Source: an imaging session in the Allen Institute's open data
# A band of fast-motion cells in a visual cortex that fast patterns quieten

A high-contrast pattern racing across the visual field might be expected to rouse the primary visual cortex. In this mouse it did the reverse. Stripes moving at 200 to 375 degrees per second held about three neurons in five below their activity on a steady grey screen, whether the animal ran or rested. A small minority answered vigorously, and most of those lay in a single band, about 200 to 245 µm deep. Forty micrometres below that band, more than three quarters of the cells were suppressed.

The same tissue changed character when the mouse stopped running. Over tens of seconds of stillness it became ready to oscillate, until about three in five clearly visible patterns set all the imaged depths pulsing about five times a second. The cells went on reporting the direction of motion throughout.

## The circuit and the experiment

Primary visual cortex (V1) receives the eye's signals through the thalamus, chiefly in layer 4 and the lower part of layer 3. Layers 2 and 3 pass them on to other cortical areas. Layer 1, at the surface, holds only scattered inhibitory cells. Other work has shown that local inhibition strongly limits responses to large patterns (Adesnik and colleagues, 2012), and that running roughly doubles visual responses (Niell and Stryker, 2010).

This mouse, a male of five and a half months, made the calcium indicator jGCaMP8s in excitatory and inhibitory neurons alike. The indicator was tethered to ribosomes, which keeps it mostly in cell bodies. The recording is therefore a broad census of the local population, although it cannot tell cell types apart. It covers 1,819 neurons in a column 400 µm wide, at eight depths from 32 to 323 µm. Each depth was imaged about 11 times a second. Because pairs of depths were visited in turn, activity shared by the column could be followed 43 times a second. Activity is given as ΔF/F, the percentage rise in a cell's fluorescence above its baseline.

There was no task and no reward. For an hour the mouse watched drifting stripes, or gratings, each shown for two seconds in one of eight directions and followed by a second of grey. One series varied contrast from 5% to 80% at a drift rate of 1 Hz, meaning one stripe cycle per second. Another varied drift rate from 1 to 15 Hz at 80% contrast, which is called "strong" below. Stripe width was fixed, so speed and flicker rate rose together. Both series were repeated after six minutes of steady grey. Of the 1,120 trials, 28 were left blank. The mouse chose to run during 499 trials, typically at 23 cm/s, and was still during 518. The logged grating times lagged the cells' responses by one second and have been shifted to match, so absolute delays are approximate.

A cell is called driven if its best grating in one half of the session also raised its activity in the other half. By that standard 46% of cells were driven in at least one series, and, as usual in V1, they tended to be sharply selective for orientation.

## Fast-motion cells gather at one depth

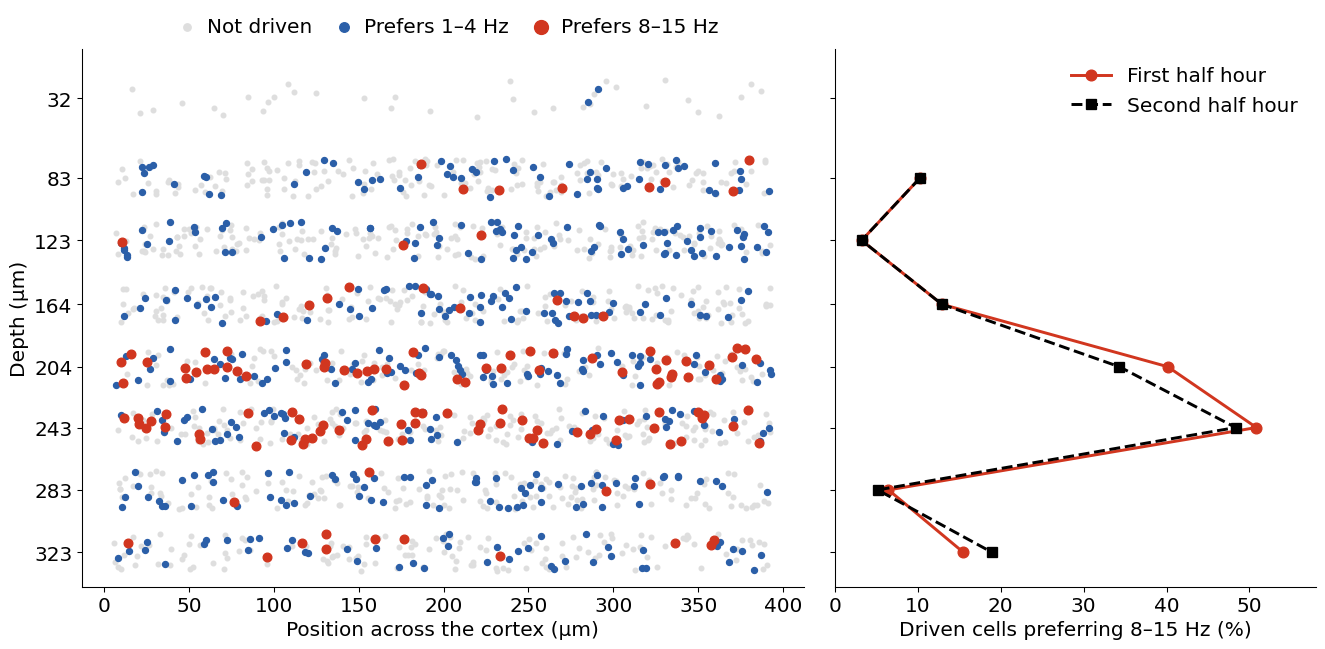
The drift-rate series drove 639 cells. Most preferred slow or moderate motion, but 143 preferred 8 or 15 Hz. The left panel shows the column from the side, with the cells of each depth spread out for visibility. At 204 and 243 µm, fast cells made up 41% of driven cells (106 of 257). At all other depths together they made up 10% (37 of 382). The lower edge was abrupt: the share fell from 46% at 243 µm to 5% at 283 µm. It recovered somewhat, to 19%, at the deepest level.

Fast cells were also among the most vigorous. Their median best response was 32% ΔF/F, twice the 15% of cells preferring 1 Hz. They were not blind to slow motion, but a 1 Hz grating drew only about a sixth of their best response.

The band appeared in both halves of the hour, as the right panel shows. It was there during running (47% of driven cells inside, 13% outside) and during rest (39% and 11%). It persisted among cells with equally noisy signals, and on both sides of a large blood vessel that crossed the field. None of 10,000 random reassignments of cells to depths produced so concentrated a band.

The order was mainly vertical. Within the band, fast and slow cells mingled, although at 243 µm fast cells were commoner on one side of the vessel (70% of driven cells against 39%). Two driven cells at the same depth had about equally similar drift-rate tuning whether they were 30 to 60 µm apart or more than 250 µm apart (mean correlations of 0.18 and 0.19). A step of 80 µm in depth cut the similarity to about 0.07. Larger steps restored it, as expected if slow cells lie both above and below the band. Orientation showed no comparable order. Only cells within 15 µm of each other at the same depth had similar orientation tuning, and such neighbours may simply share light.

Thalamic neurons are known to favour faster drift than V1 neurons do (Camillo and colleagues, 2020), and the properties of layer 2/3 cells are known to change gradually with depth (Weiler and colleagues, 2022). A peak with a sharp lower edge suggests something more specific. The band probably lies near the border of layers 3 and 4, and a reasonable guess is that a fast thalamic pathway ends there, or that a distinct cell type lives there. The layers were not confirmed anatomically, and one column cannot show how far the band extends.

## Fast gratings lower the population's activity

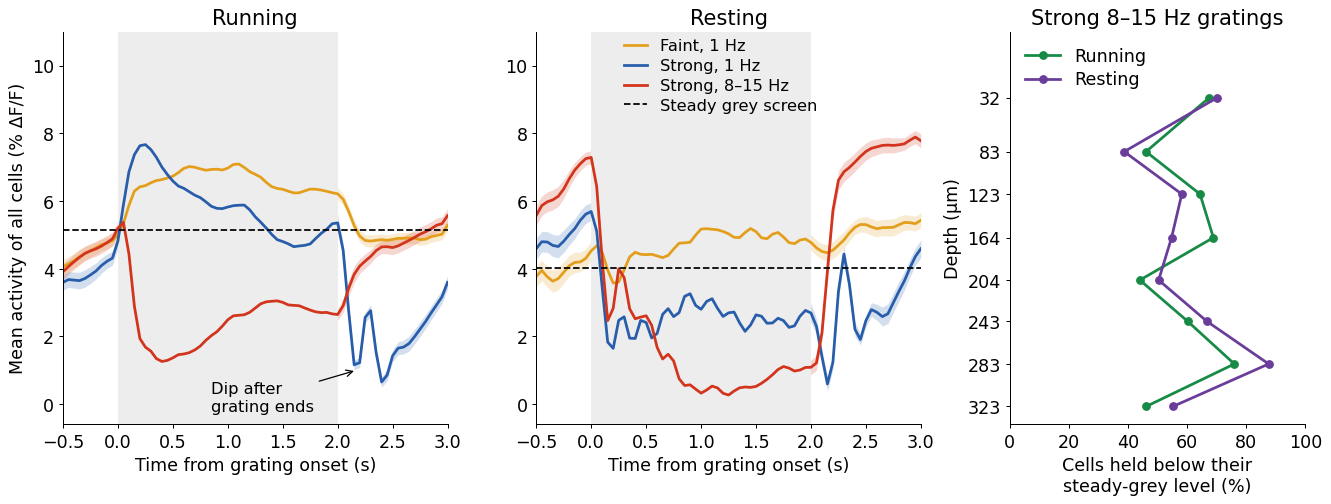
The first two panels show the mean of all cells, with the grating period shaded. The dashed line marks activity during the six minutes of steady grey, about 4% ΔF/F at rest and 5% during running. Strong 8 to 15 Hz gratings held the mean well below that, at 1.3% in the resting mouse and 2.4% in the running one. Averaged over directions, 59% of cells were reliably suppressed in each state. Only 7% were reliably raised at rest, and 13% during running. Suppression was most widespread at 283 µm, directly beneath the fast band, where it reached 88% of cells at rest and 76% during running. At 204 µm the corresponding figures were 50% and 44%. Cell bodies dimmed about twice as much as the tissue around them, so stray background light does not account for it.

The grey second between gratings was not a neutral state. At rest the population rebounded after a fast grating to nearly 8% ΔF/F, whereas during running it tended to stay below its steady level. Measured from that second, fast gratings suppressed 78% of cells at rest and 46% during running, a gap that mostly reflects where the cells started.

For slow gratings, behaviour mattered more. Compared with steady grey, a strong 1 Hz grating suppressed 32% of cells and raised 10% at rest. During running it suppressed 18% and raised 33%, and after a brief peak the mean settled near its grey level.

A plausible mechanism is that a large grating excites the few cells tuned to it while recruiting inhibition that reaches most of the others. Somatostatin-expressing interneurons, which sum activity over wide areas, are known to damp responses to large patterns. A loss of background drive from the thalamus could contribute as well. In either case the cells had appreciable activity to lose, so a grey screen is far from a silent condition for this cortex.

## Faint gratings have their own cells

More contrast did not mean more activity. At rest, the population mean fell steadily from 4.9% ΔF/F at 5% contrast to 1.9% at 80%. During running it was 6.4% at the faintest contrast, peaked at 6.8% at 20% contrast, and fell to 5.3% at the strongest.

Of the 597 cells driven in the contrast series, 138, or 23%, responded best at 5% or 10% contrast. The preference was stable. Cells that favoured faint gratings in one half of the session gave, in the other half, responses of 15 to 20% ΔF/F at 5% contrast and only 3 to 5% at 80%. The faintest gratings were represented well enough that their direction could be read from the population on all 55 running trials and on 47 of 49 resting trials. Chance is one in eight.

Layer 1 leaned the same way. Few of its 37 cells counted as driven, yet during running 18 were more active with faint gratings than with strong ones, and 6 showed the reverse.

Millman and colleagues (2020) found that interneurons expressing the peptide VIP respond to low contrast, that somatostatin cells respond to high contrast, and that many pyramidal cells in layer 2/3, and some in layer 4, prefer faint gratings. Since VIP cells inhibit somatostatin cells, faint patterns may pass through the circuit before its main brake engages. That account fits these cells. They occurred at every depth, with only a weak tendency to be rarer at 83 and 123 µm (15% of driven cells) and commoner at 243 µm (34%).

## Stillness slowly releases a five-per-second rhythm

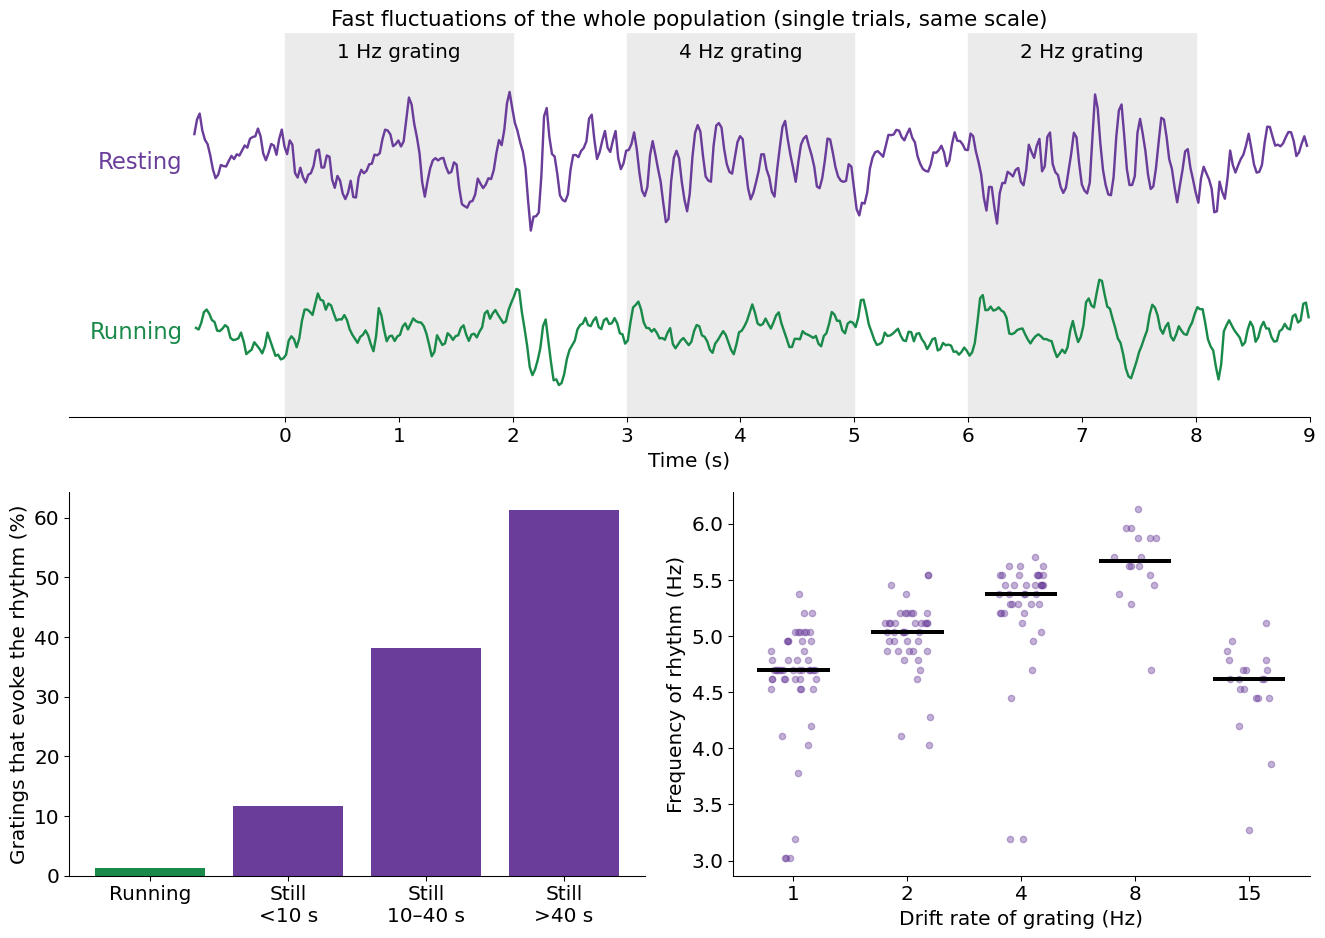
In the resting mouse, a grating often broke the population's activity into regular pulses, with a median frequency of 5.0 Hz. The top panel shows the same three drift rates presented during rest and during running. Among gratings of at least 20% contrast, 208 of 420 evoked the rhythm at rest, against 5 of 371 during running. A trial counts as rhythmic here when power near 5 Hz exceeds about seven times its typical running level. At rest, 8 to 15 Hz gratings met that standard on only about a third of trials, faint gratings on 14%, and stretches of grey about as rarely as faint gratings. The rhythm usually needed both a quiet animal and a substantial stimulus.

Stopping was not enough. Within 10 seconds of the end of a run, only 12% of gratings evoked the rhythm. Between 10 and 40 seconds, 38% did, and after 40 seconds, 61%. The probability rose from early to late in all eight rest periods long enough to compare. The cortex thus takes tens of seconds to settle after the legs have stopped.

Nearly the whole column joined in. Some 96% of cells were locked to the rhythm, and 76% remained so after the full signal of the surrounding tissue was discounted. Virtually all the locked cells rose and fell together. This argues against movement of the brain, which would brighten some cells and dim others.

The rhythm did not copy the stimulus, but the stimulus shifted its pace. Gratings drifting at 1, 2, 4 and 8 Hz evoked rhythms of 4.7, 5.0, 5.4 and 5.7 Hz. At 15 Hz the rhythm fell back to 4.6 Hz. This sequence appeared in both halves of the session. An eightfold change in drift rate therefore moved the rhythm by only about a fifth, as expected of an oscillator with its own timing.

Visually evoked rhythms of 3 to 5 Hz are known from electrical recordings in mouse V1 (Einstein and colleagues, 2017) and have been tied to the loop between cortex and thalamus (Nestvogel and McCormick, 2022). They also grow with stimulus familiarity (Gao and colleagues, 2021). Some of those studies found them in aroused animals too, so the near-absence of a sustained rhythm during running is notable. A plausible explanation of the slow build-up is that arousal signals such as acetylcholine and noradrenaline ebb after a run, leaving thalamic cells prone to rhythmic bursts. Neither the thalamus nor the pupil was measured for this account, so that remains a guess.

## Rest weakens responses and delays some, but preserves direction

A rhythm that sweeps up nearly every cell might be expected to erase what those cells signal. Their responses were indeed smaller when it appeared. Driven cells answered their best grating with a mean of 38% ΔF/F during running, 21% at rest without the rhythm, and 15% with it.

Rest also delayed the slow cells. Those preferring 1 or 2 Hz reached half their sustained response in about 0.15 seconds during running. At rest they showed no rise at all for that long, while the population as a whole dipped, and reached the halfway point only at about 0.27 seconds. Cells preferring 4 Hz also started late at rest, but had caught up by the halfway point. Fast cells, shown their own preferred gratings, took about 0.2 seconds in both states.

Yet direction could be read correctly from the population on every one of the 208 rhythmic trials. Random sets of only 100 cells identified the direction of strong gratings on 92% of rhythmic trials, 88% of other resting trials and 92% of running trials. Nor did the rhythm explain the suppression described above, which for fast gratings was deeper on trials without it. The rhythm seems to govern when cells may fire, while their tuned inputs still determine which cells fire most. This holds for directions 45 degrees apart, judged over nearly two seconds. Finer or quicker judgements might suffer.

## The end of a slow grating is an event of its own

When a strong 1 Hz grating vanished, the population did more than relax. In the running mouse, mean activity dropped from 5.1% to 1.2% ΔF/F within 0.2 seconds, well below the 3.9% that preceded the grating. It rebounded at 0.3 seconds and fell again at 0.4 seconds, tracing the double notch marked in the second figure. Activity sank below both its earlier levels on 85% of these trials. Cells that the grating had not excited dipped too, and running speed did not change.

The dip also occurred at rest. It grew with contrast, and it was absent after 8 to 15 Hz gratings, whose removal let activity rise. One possible reason is that slow stripes leave a patterned afterimage, so that the switch to grey acts as a sudden new stimulus, whereas fast stripes average out. The two troughs, about a quarter of a second apart, resemble a cycle of the resting rhythm. The running cortex may contain the same oscillator, damped so heavily that it rings only once.

## Few cells are indifferent, and some are extreme

Although fewer than half the cells were driven, the activity of 98.5% depended on which stimulus was shown. That figure barely changed when the surrounding tissue's signal was taken into account. About two thirds of the cells that depended on the stimulus without being driven were suppressed by strong gratings. Only 27 cells showed no dependence. Ten of those lay at the edge of the image, five were in layer 1, and six more were barely brighter than their surroundings. Among the cells visible in this column, there is little sign of a population untouched by vision.

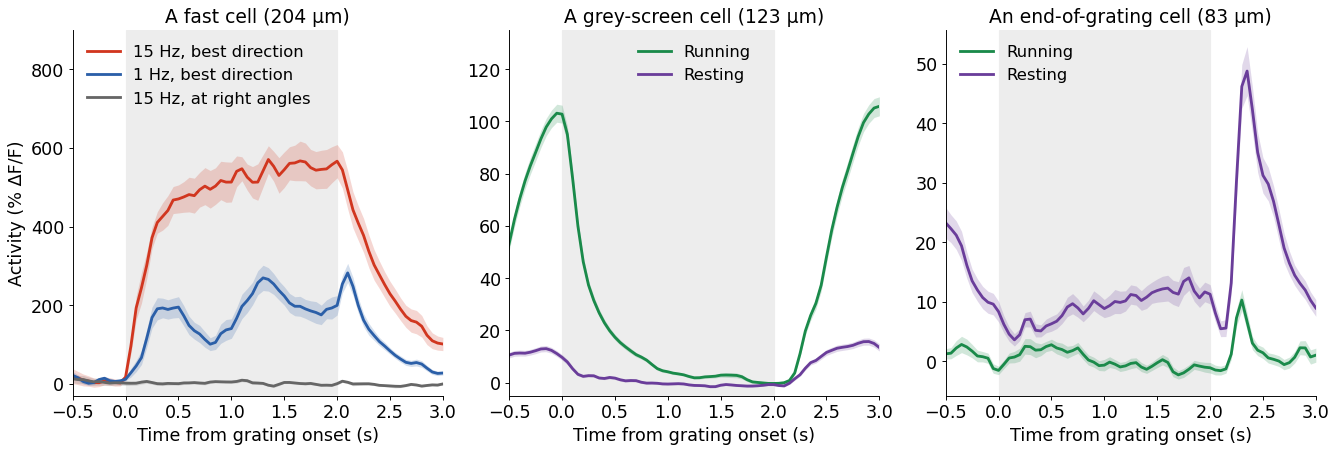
Three cells show how far individuals depart from the average. The strongest responder to the drift-rate series sat in the fast band. It reached about 500% ΔF/F for one direction at 15 Hz, some 25 times the median driven cell, and hardly responded to stripes at right angles.

The second cell was most active when the mouse ran in front of a blank screen. Between gratings it averaged 86% ΔF/F during running and 12% at rest, about twice its levels on steady grey, and strong gratings all but shut it off. It was an extreme case of a wider pattern: 114 cells, 6% of the total, stayed below their grey-screen level for all 40 combinations of direction and drift rate. On steady grey, running doubled the activity of that group while raising the mean of the others far less. VIP interneurons are known to behave this way, but nothing here establishes these cells' identity.

The third cell was nearly silent during running. At rest it gave a burst of about 50% ΔF/F a third of a second after a strong, slow grating ended, just as the population rebounded from its dip. About twenty cells gave such a burst at rest in both halves of the session, most of them more weakly, and several did so during running too. They may fire on release from inhibition, and could signal that a pattern has just disappeared.

